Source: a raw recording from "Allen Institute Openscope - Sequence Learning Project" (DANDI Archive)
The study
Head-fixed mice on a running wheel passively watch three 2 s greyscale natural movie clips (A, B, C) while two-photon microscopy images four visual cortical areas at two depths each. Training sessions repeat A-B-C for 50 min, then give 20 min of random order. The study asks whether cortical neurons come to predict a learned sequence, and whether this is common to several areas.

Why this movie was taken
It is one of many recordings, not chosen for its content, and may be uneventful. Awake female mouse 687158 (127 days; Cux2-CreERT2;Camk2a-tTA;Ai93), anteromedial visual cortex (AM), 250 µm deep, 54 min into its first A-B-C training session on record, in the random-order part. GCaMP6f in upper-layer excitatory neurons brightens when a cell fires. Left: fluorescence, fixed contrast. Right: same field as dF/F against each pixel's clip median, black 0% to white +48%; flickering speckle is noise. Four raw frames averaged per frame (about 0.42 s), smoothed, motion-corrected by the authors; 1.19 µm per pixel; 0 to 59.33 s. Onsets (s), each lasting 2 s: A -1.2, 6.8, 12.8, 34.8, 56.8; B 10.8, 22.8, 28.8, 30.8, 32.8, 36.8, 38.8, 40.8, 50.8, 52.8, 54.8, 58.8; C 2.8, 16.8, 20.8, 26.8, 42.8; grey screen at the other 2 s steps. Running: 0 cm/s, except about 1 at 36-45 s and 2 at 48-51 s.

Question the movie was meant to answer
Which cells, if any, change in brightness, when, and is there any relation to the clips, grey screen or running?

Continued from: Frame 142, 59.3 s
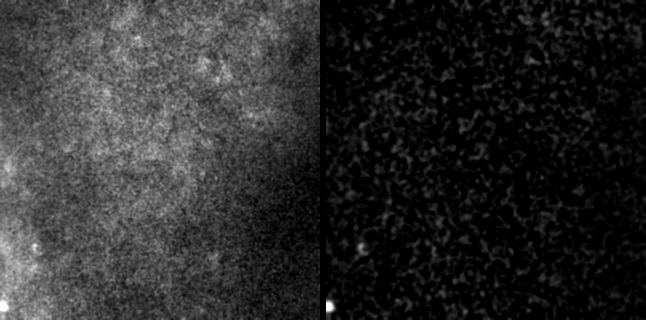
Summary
Upper-layer pyramidal neurons in AM combine visual input with feedback from other cortical areas. GCaMP6f reports their spiking as calcium rises that fade within about a second. Through the minute most visible cells stay quiet while a few fire in turn. Early events are weak and brief (0 to 18 s), apart from a clear burst on grey at 9.7 s. A lower-left neuron fires at the onset of the first three Cs (2.9, 17.3, 21.0 s) and not in the last two. From 19.4 s a low cell bursts on grey and stays active past 24 s. An upper-left cell fires in B at 24.4 s and again on grey at 26.1 s. From 33.2 s a different upper-left neuron fires in seven consecutive B clips, up to 56.8 s. A right-side cell bursts once in A at 35.3 s. The lower-left-edge neuron is active for seconds at a time (36.2 to 44.6 s, 53.0 to 54 s, and from 56.4 s). A left-edge cell bursts at 48.0 s, on grey, as running resumes. Upper-edge cells fire in A at 57.6 to 58.1 s.

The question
Largely answered for single cells. About thirty change clearly, at different times. One upper-left neuron has a convincing relation to a clip: it responded in all seven Bs from 32.8 to 54.8 s, usually starting 0.3 to 0.6 s after onset, peaking near 1 s, and often dipping between clips. This would be unlikely if B were unrelated to its firing, even allowing for the number of cells examined, but B clips cluster in time. It failed in the four earlier Bs and was silent 0.5 s into the last, so state matters too. In a recording of the same field four days later, a cell at this spot again fired mainly in some Bs and not others, which supports the preference. The lower-left neuron's C-onset firing is only suggestive. Strong bursts on grey at 9.7, 19.4, 26.1 and 48.0 s show that a clip is not required. Running coincides with one of these bursts and with a diffuse rise of up to about 3% near 50 to 51 s, but similar rises also occur at rest. One minute of random order cannot test sequence prediction.

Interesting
1. The B-preferring neuron switches from ignoring B to following every one, before running begins. Arousal, eye position or recent repetition of B could open the response. I am fairly sure of the switch, not of its cause. Pupil and eye tracking, with all B trials of the session, would test it.

2. Two neurons stay active for several seconds, across clip and grey boundaries, while most transients are short. Renewed peaks in both show repeated spiking rather than slow calcium decay alone. Persistent local drive or slow depolarization could sustain it. Spike inference at full frame rate, or patch recording, could separate these; single spikes are mostly missed in this line at this field of view (PMC8060029).

3. Brief diffuse rises of about 2 to 4% occur on grey and in A, B and C (5.5, 12.2, 13.9, 18.1, 20.6, 57.6 s). They grow with tissue brightness, without sideways movement or blur, so brain movement is not a good explanation. Rises of this size recur in this mouse's recording four days later but not in another mouse's AM recording. Shared neuropil activity or an excitation-light fluctuation could cause them. Epileptiform events were seen in one of seven mice of this cross and are typically absent in visual cortex (PMC5604087), so they are a remote possibility. The simultaneously imaged planes and LFP could distinguish these.

